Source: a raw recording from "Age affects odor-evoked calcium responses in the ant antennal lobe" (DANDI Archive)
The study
The authors image odour-evoked calcium signals in the antennal lobe of living clonal raider ants (Ooceraea biroi), about two weeks old (nurse-like) or two months old (forager-like), to ask whether odour coding differs with age. Ants were given five general odorants, two alarm pheromones or paraffin oil solvent, with odours at 3% or 48%.

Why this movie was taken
It is one of many recordings in that collection, not chosen for what it shows. A 61-day-old worker (clonal line B; ie1-DsRed, ObirOrco-QF2, 15xQUAS-GCaMP6s) receives 48% 4-methyl-3-heptanone, an alarm pheromone, triggered from 2.4 to 7.4 s. GCaMP6s reports calcium in Orco-positive olfactory sensory axons in the glomeruli. Right antennal lobe by two-photon; up lateral, right anterior, though the picture may be rotated or mirrored. Top row: mean of 4 planes 25-70 µm deep; bottom: 4 planes 85-130 µm; other glomeruli are missed. Left: fluorescence. Right: dF/F against the first 3 volumes (dark grey no change, brighter a rise, black a fall). 40 volumes, 1.21 s apart, 0-47.18 s; 0.385 µm per pixel. Planes were aligned in x and y only: depth shifts can cause flicker or lobe-wide mottling, and bleaching slow dimming.

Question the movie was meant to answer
Does fluorescence in the antennal lobe change around the odour pulse, and if so where, when and for how long, as distinct from motion or bleaching?

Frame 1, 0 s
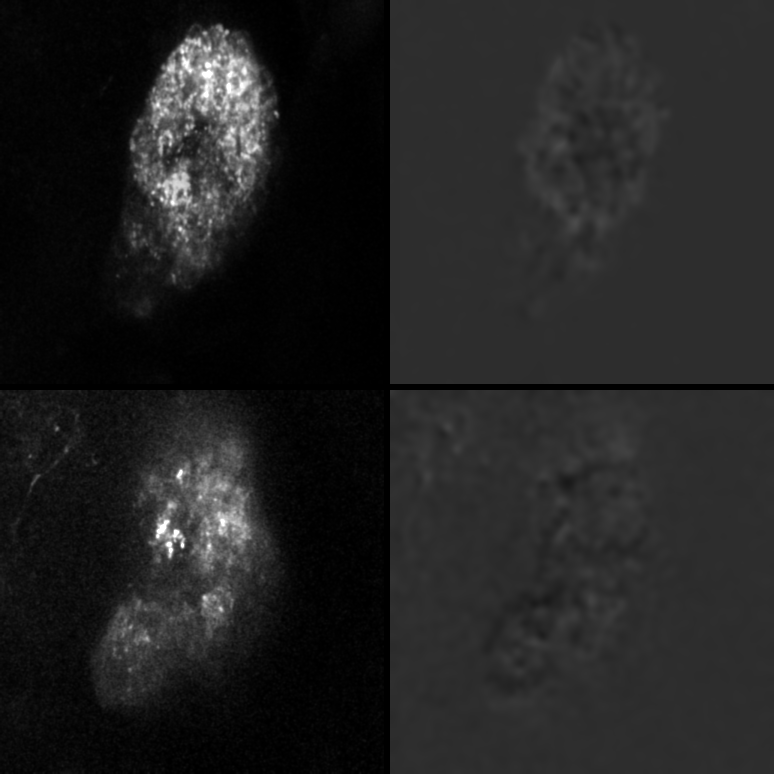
The antennal lobe is at rest, before the odour. This is the ant's first olfactory relay: sensory neurons in the antenna send axons here, and those sharing a receptor generally converge on the same glomerulus, where they synapse onto projection neurons and local interneurons. Orco is the co-receptor that odorant receptors need to form ion channels. When odour opens them, the neurons spike, calcium enters the axon terminals through voltage-gated channels, and transmitter is released; GCaMP6s reports that calcium.

The shallow planes show a densely innervated lobe with finely granular axon terminals, while the deeper planes show a cluster of very bright spots and a smoother, rounded, dimmer compartment towards the medial side. Such brightness reflects axon density, GCaMP expression and resting calcium together, so it does not by itself mean activity. dF/F stays near zero, with only faint mottling that follows tissue texture, probably from slight movement and noise; this volume is also part of the baseline, so a near-zero value is expected.

The pulse will test which glomeruli detect 4-methyl-3-heptanone in this old, forager-aged worker. In earlier work on this species, alarm pheromones activated only a few glomeruli, so a response here could be small and local.

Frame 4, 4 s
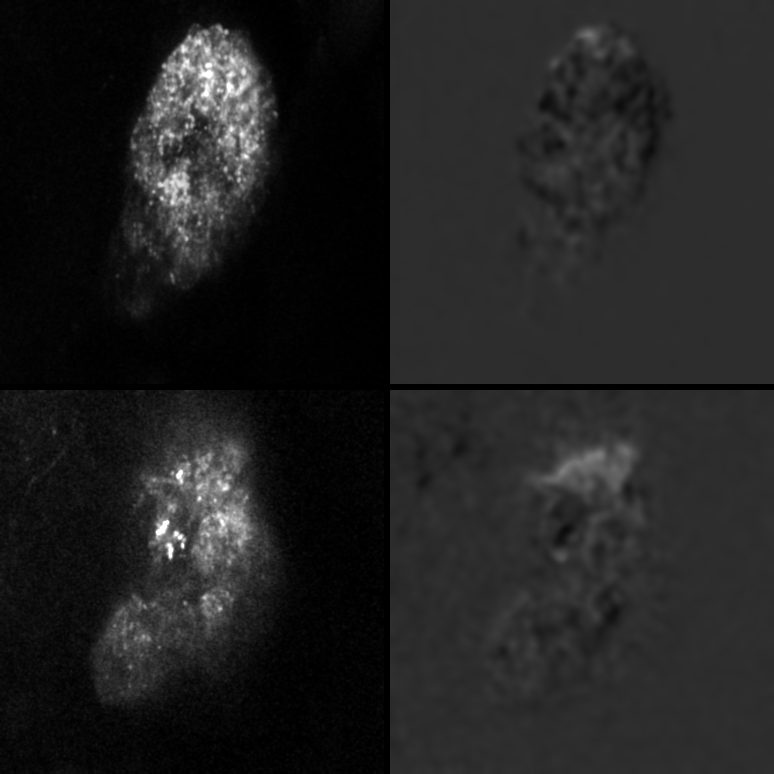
About 1.2 s after the odour trigger, axon terminals at the lateral end of the deep planes brighten together by nearly 30%, the first candidate response to the alarm pheromone. The rise fills a wedge with a fairly sharp lateral edge, while most of the lobe, including the rounded medial compartment, stays near baseline. If it is calcium, 4-methyl-3-heptanone has probably opened receptors on the sensory neurons feeding one or a few glomeruli there, driving spikes and calcium entry at their terminals.

Movement is a serious alternative. The pattern of granules in the wedge departs from its resting pattern just as it brightens, and the shallow lobe is mottled with dark patches and a faintly brighter lateral tip, as if a depth shift had brought different axons into the planes. The same lateral edge also flickers before odour arrives in another recording of this ant. The thin fibre outside the lobe is dimmer too, but it was already fading before the trigger, so it is a weaker guide. A calcium response should outlast the shift or decay smoothly after the pulse; a brightness step that tracks the texture would not be odour coding.

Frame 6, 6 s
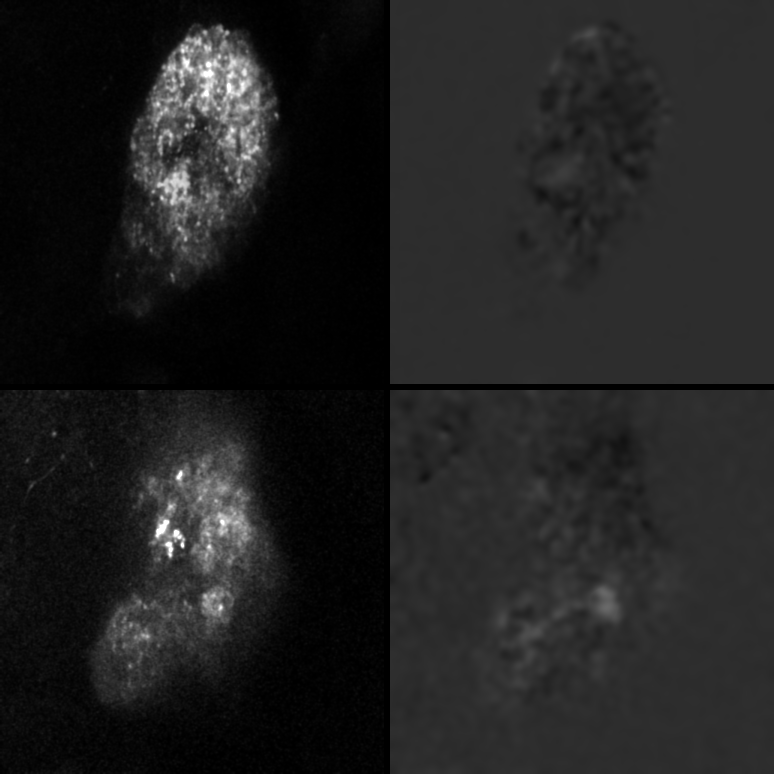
The lateral wedge of axons does not behave like a sustained odour response. Its rise is much weaker by 5 s and slightly below baseline by 6 s, although the odour is still on. Fast adaptation could shorten a response, but the granules in the wedge also regain their resting pattern by 6 s, so the lobe has probably moved back close to its starting depth. The wedge now looks mainly like movement.

Meanwhile a small round glomerulus, anterior to the large medial compartment, goes from partly dark at 4 s to about 12% above baseline at 5 s and about 20% at 6 s. It is about 11 µm across, and its compact outline fits calcium entering the terminals of one sensory neuron class during the pulse, making it a better candidate for the alarm pheromone response. It changed opposite to the wedge, and a thin streak in the medial compartment brightens too, as a shift in depth could also produce; yet its signal is now well above baseline at a depth that matches rest, which favours calcium. Persistence while the lateral axons hold steady would strengthen that.

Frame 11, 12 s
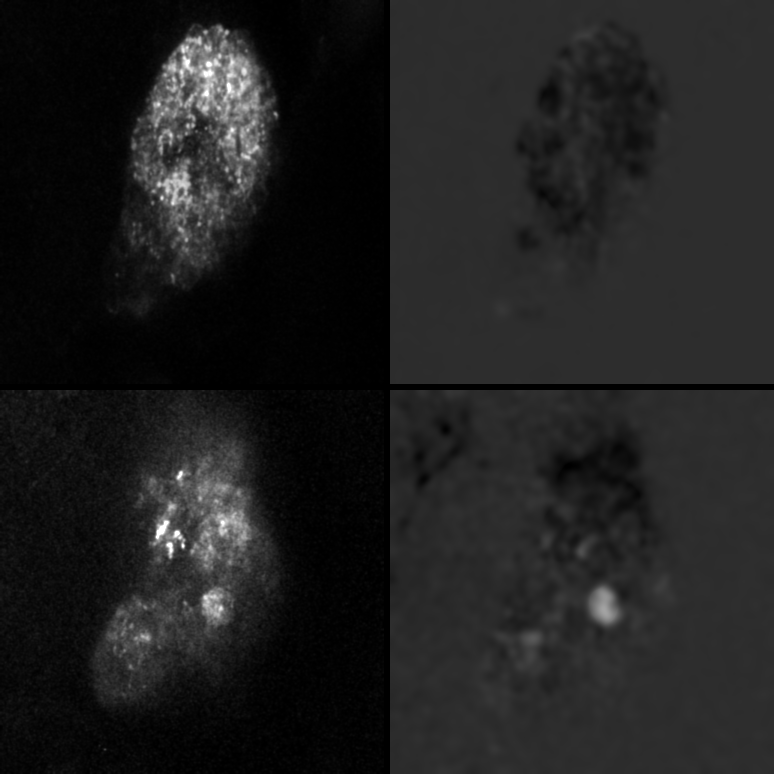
The small glomerulus anterior to the medial compartment is now the strongest candidate for an alarm pheromone response, and probably a real one. Its signal pauses near 20% at 7 s, climbs to about 47% by 10 s and peaks near 50% at 12 s, filling a compact, sharp-edged outline, as expected if one class of sensory axons had raised its terminal calcium. The lateral axons meanwhile fall at 8 s, return near baseline at 10 s and fall again, yet the glomerulus stays bright throughout. Texture in both the lateral axons and the shallow lobe keeps its resting pattern over these seconds, so a drift in depth is an unlikely cause.

The timing is slow: more than half the rise comes after the trigger ended at 7.4 s. Slow delivery or lingering odour could keep the receptors active; slow GCaMP6s decay alone would not explain a continuing rise. Slow timing does not count against calcium, because two other ants given the same odour each show one compact glomerulus that starts near 5 to 6 s and climbs past the end of the pulse. The medial patch stays weak, and the slightly darker shallow lobe suggests bleaching rather than inhibition.

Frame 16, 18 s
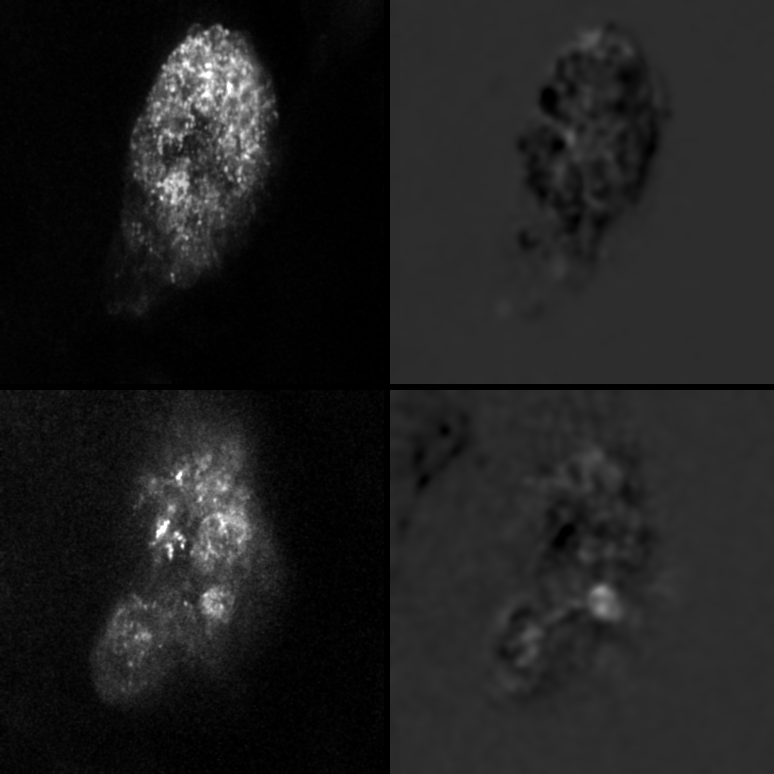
The small glomerulus anterior to the medial compartment has passed its peak but stays elevated until 18 s, more than 10 s after the trigger ended. Its signal has fallen by about two-fifths, from roughly 50% above baseline at 12 s to 30% at 18 s. Its sensory axons are probably still being driven by 4-methyl-3-heptanone lingering in the air or on the antenna, or are firing on after the odour while the receptors slowly adapt; GCaMP6s decay alone should have brought a brief response down further by now.

Movement still shapes part of the signal. The lateral axons go from dark at 13 s to raised at 15 s, dark again at 17 s and slightly raised at 18 s, and the glomerulus is a little dimmer when they are brighter. It nevertheless stays well above baseline in both positions. At 17 s the granules in the lateral axons and the shallow lobe match their resting pattern, yet the glomerulus is still raised by about 40%, so a lasting drift is a poor explanation.

A thin strand, possibly an axon bundle, appears between the glomerulus and the medial compartment at 17 to 18 s. The compartment's mixed light and dark texture suggests it moved into the planes.

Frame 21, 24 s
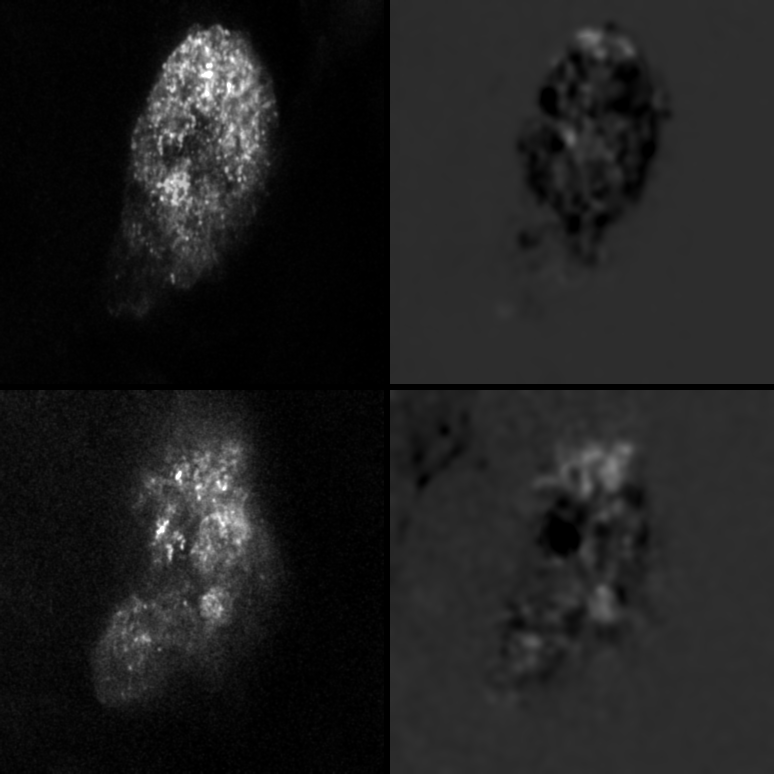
The small glomerulus anterior to the medial compartment continues the decline that began after 12 s: about 28% above baseline at 19 to 21 s, 21 to 26% at 22 to 23 s, and 18% at 24 s. This would fit sensory terminals slowly clearing calcium as 4-methyl-3-heptanone leaves the antenna or the receptors adapt, well after the pulse.

The lateral axons provide a useful check. They step up at 19 s and stay raised, at a similar level at 19 and 24 s, while the glomerulus fades, so their movement does not simply set its brightness.

Depth is still changing, however. The lateral axons now show a different set of granules from rest, and the shallow lobe brightens only at its lateral tip. The round dark area marks the very bright spots themselves, which have been dimming since about 13 s and are now about a quarter dimmer; bleaching of these intense structures or a shift out of the planes explains this better than late inhibition. A tilt or shift could therefore still contribute a little to the glomerulus's decline.

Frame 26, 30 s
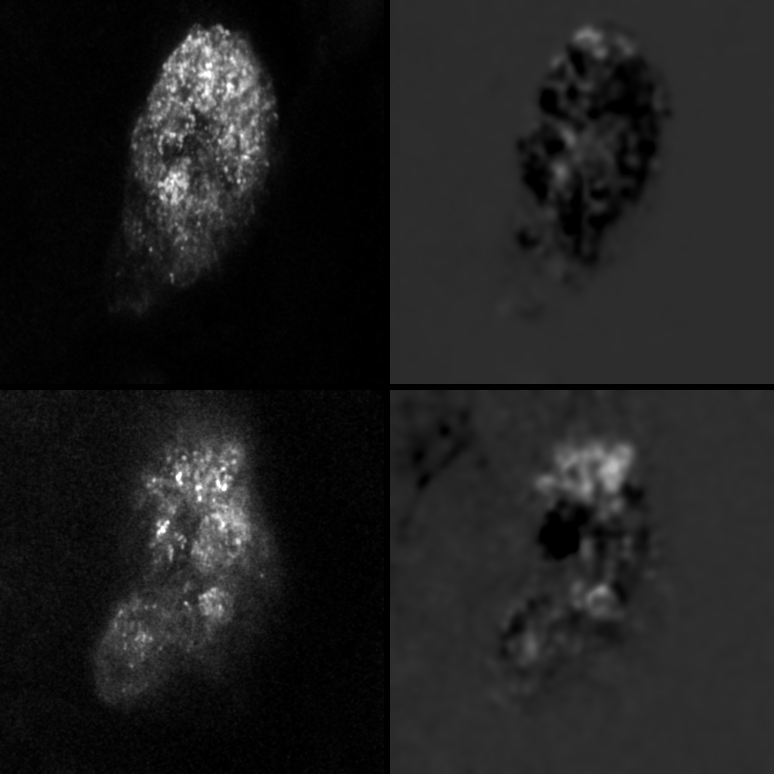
The small glomerulus anterior to the medial compartment has lost most of its signal, and what remains is strongly shaped by movement. Averaged over its outline it is only about 7% above baseline at 25 s, recovers to about 18% at 27 s, and lies at 4 to 8% from 28 to 30 s, against a peak near 50%. The slow fall fits sensory terminals returning toward rest. The brief recovery does not need new firing: the lateral axons fall below baseline at 27 s just as the glomerulus fills in, then climb to a strong rise by 30 s.

From 28 to 30 s the glomerulus shows a bright rim around a dimmer centre. One class of sensory terminals would probably not confine calcium to a rim; a changed slice through the glomerulus, or a slight misalignment, explains this better. As the lateral axons rise, their granules also differ most from the resting pattern, so this is depth movement, not a late alarm pheromone response. These opposite swings amount to about a tenth of baseline, too small to have produced the earlier peak. The dark area around the very bright spots persists throughout.

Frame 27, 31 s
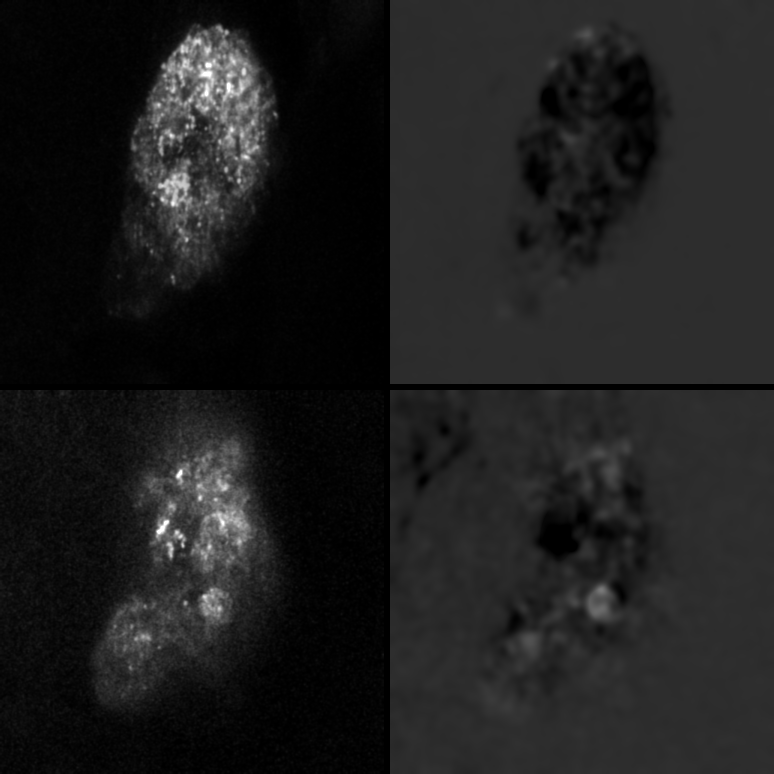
The lobe has moved in depth again, and there is no sign of a new burst of sensory activity. The lateral axons lose most of their rise within one volume (1.2 s), and their granules return close to the resting pattern as they dim. Calcium clearance would lower the GCaMP6s signal, probably more gradually, but should leave the same granules in view, so a different set of axons has most likely slipped out of the planes.

The small glomerulus anterior to the medial compartment changes the opposite way, as at 6 and 27 s: its dim centre fills in and its outline becomes more compact. That repeated pairing ties its rapid fluctuations to movement, and a dark crescent along its anterior edge suggests it has also shifted slightly sideways. With the lateral axons back near their resting state, the glomerulus is about 19% above baseline, so some residual calcium more than 20 s after the pulse is plausible, though displacement could contribute. The very bright spots brighten partly again within the same volume, which bleaching could not do, so part of their dark area is depth movement.

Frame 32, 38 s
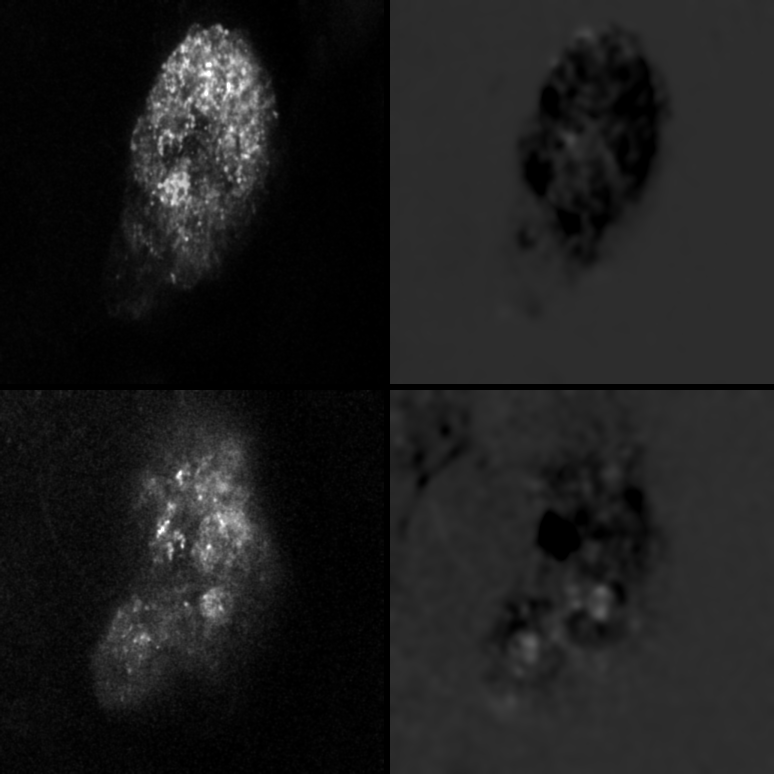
The small glomerulus anterior to the medial compartment is losing the last of its raised signal, probably as its sensory terminals clear calcium, though the moving lobe blurs the time course. The glomerulus is about 17% above baseline at 33 s, weakens to about 6% at 35 to 36 s and is little changed, about 8%, at 38 s. The lateral axons are slightly raised from 34 to 36 s and drop below baseline at 38 s, while the patch in the medial compartment fades and returns. This small see-saw again fits a tilt or depth shift better than separate bouts of firing.

At 33 and 38 s the lateral axons are both at or below baseline with granules close to their resting pattern, so the two volumes can be compared: the glomerulus is smaller and weaker at the later time. A slow calcium decline explains this most simply, helped by general dimming of the deep lobe, but new dark tissue along its medial side, besides the persistent anterior crescent, shows that some displacement contributes. The shallow lobe darkens slightly further, as drift or bleaching would produce.

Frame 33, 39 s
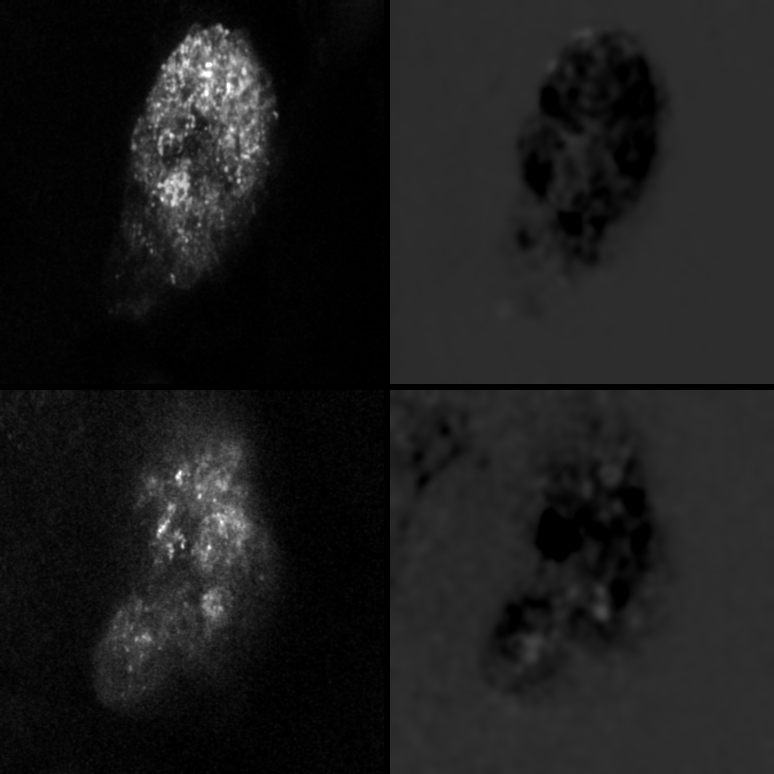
The deep part of the lobe dims at several places within one volume (1.2 s), which fits tissue leaving the imaged planes better than sensory neurons changing their firing. The small glomerulus anterior to the medial compartment keeps only a narrow raised patch, while the dark crescent at its anterior edge grows into a solid patch. The medial compartment's raised patch weakens as its lateral margin darkens, and new dark patches appear along the anterior edge of the deep lobe.

This time the lateral axons do not rise as the glomerulus fades, so the earlier see-saw does not hold; the lobe has probably moved in a different direction or tilted. Presynaptic inhibition can lower terminal calcium, but it would not readily explain paired bright and dark edges around structures that remain visible in the fluorescence. The glomerulus's drop is therefore too abrupt and too widely shared to be read as the end of an alarm pheromone response.

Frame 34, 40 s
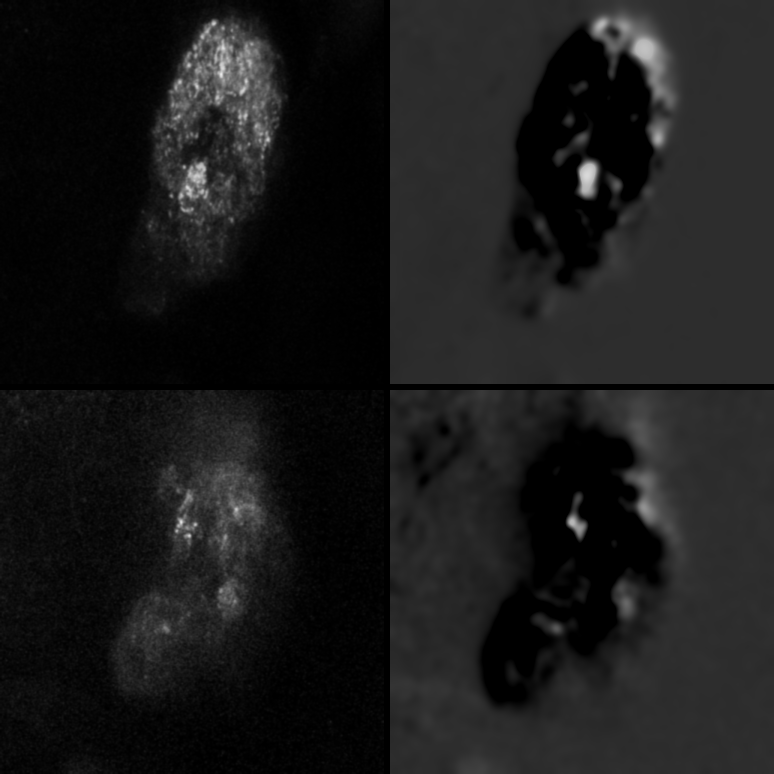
The whole antennal lobe has jumped within one volume (1.2 s), probably because the ant moved or muscle or haemolymph pressure in the head pushed the brain. The small glomerulus, the very bright spots and the dense axon cluster in the shallow lobe all shift anteriorly and slightly laterally together, by over half the glomerulus's width. dF/F brightens along the leading edge, where axons now fill formerly empty space, and turns black across most of the lobe, as fixed positions lose the tissue they held at baseline.

A lateral shift is not all of it: the shallow lobe narrows, its dark central gap widens, and the deep lateral axons lose their granules, so depth or tilt has changed too. The bright patch in the shallow lobe is the axon cluster carried to a new position, not an alarm pheromone response. The small glomerulus remains visible in fluorescence, just displaced, so its dF/F here says nothing reliable about terminal calcium, and the widespread darkness is not inhibition.

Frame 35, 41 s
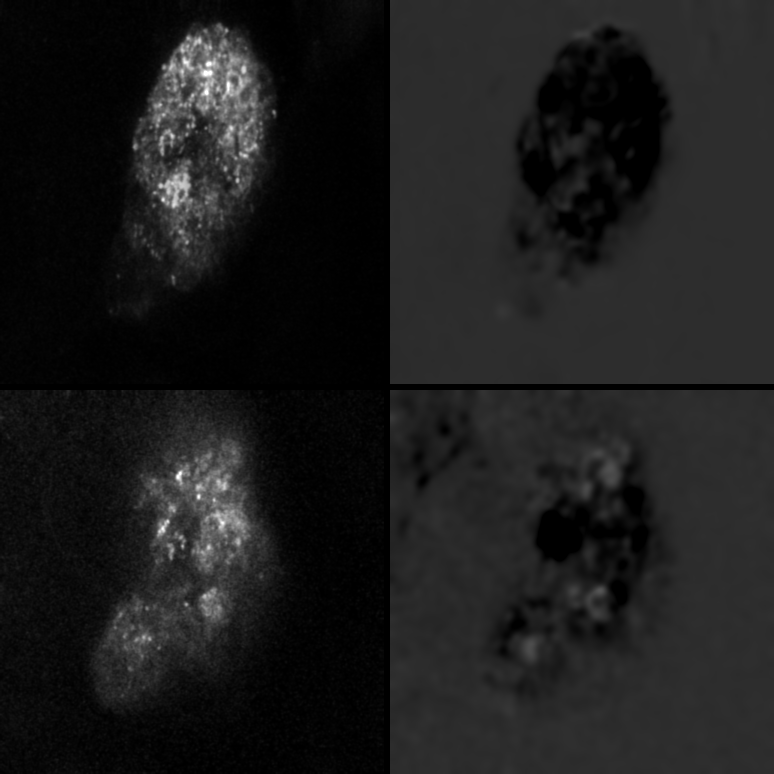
The antennal lobe springs back within one volume (1.2 s), as a brief body movement or pressure pulse would allow. The small glomerulus, the very bright spots and the shallow axon cluster all move posteriorly and slightly medially together, and the deep lateral axons regain their sharp granules. Most of the deep lobe's darkness vanishes at once, confirming that the sensory terminals had been displaced rather than inhibited.

The return is incomplete. The round dark area around the very bright spots and the dark patches along the anterior edge remain, and the shallow lobe is still dark although its axons are densely visible, so a residual shift in depth, perhaps with some bleaching, probably persists.

The small glomerulus again shows a faint raised rim around a dimmer centre, as at 28 to 30 s, but averaged over its outline it is now slightly below baseline. The rim reappears with tissue position, so it reports a changed slice, and no alarm pheromone signal is left to measure in this glomerulus.

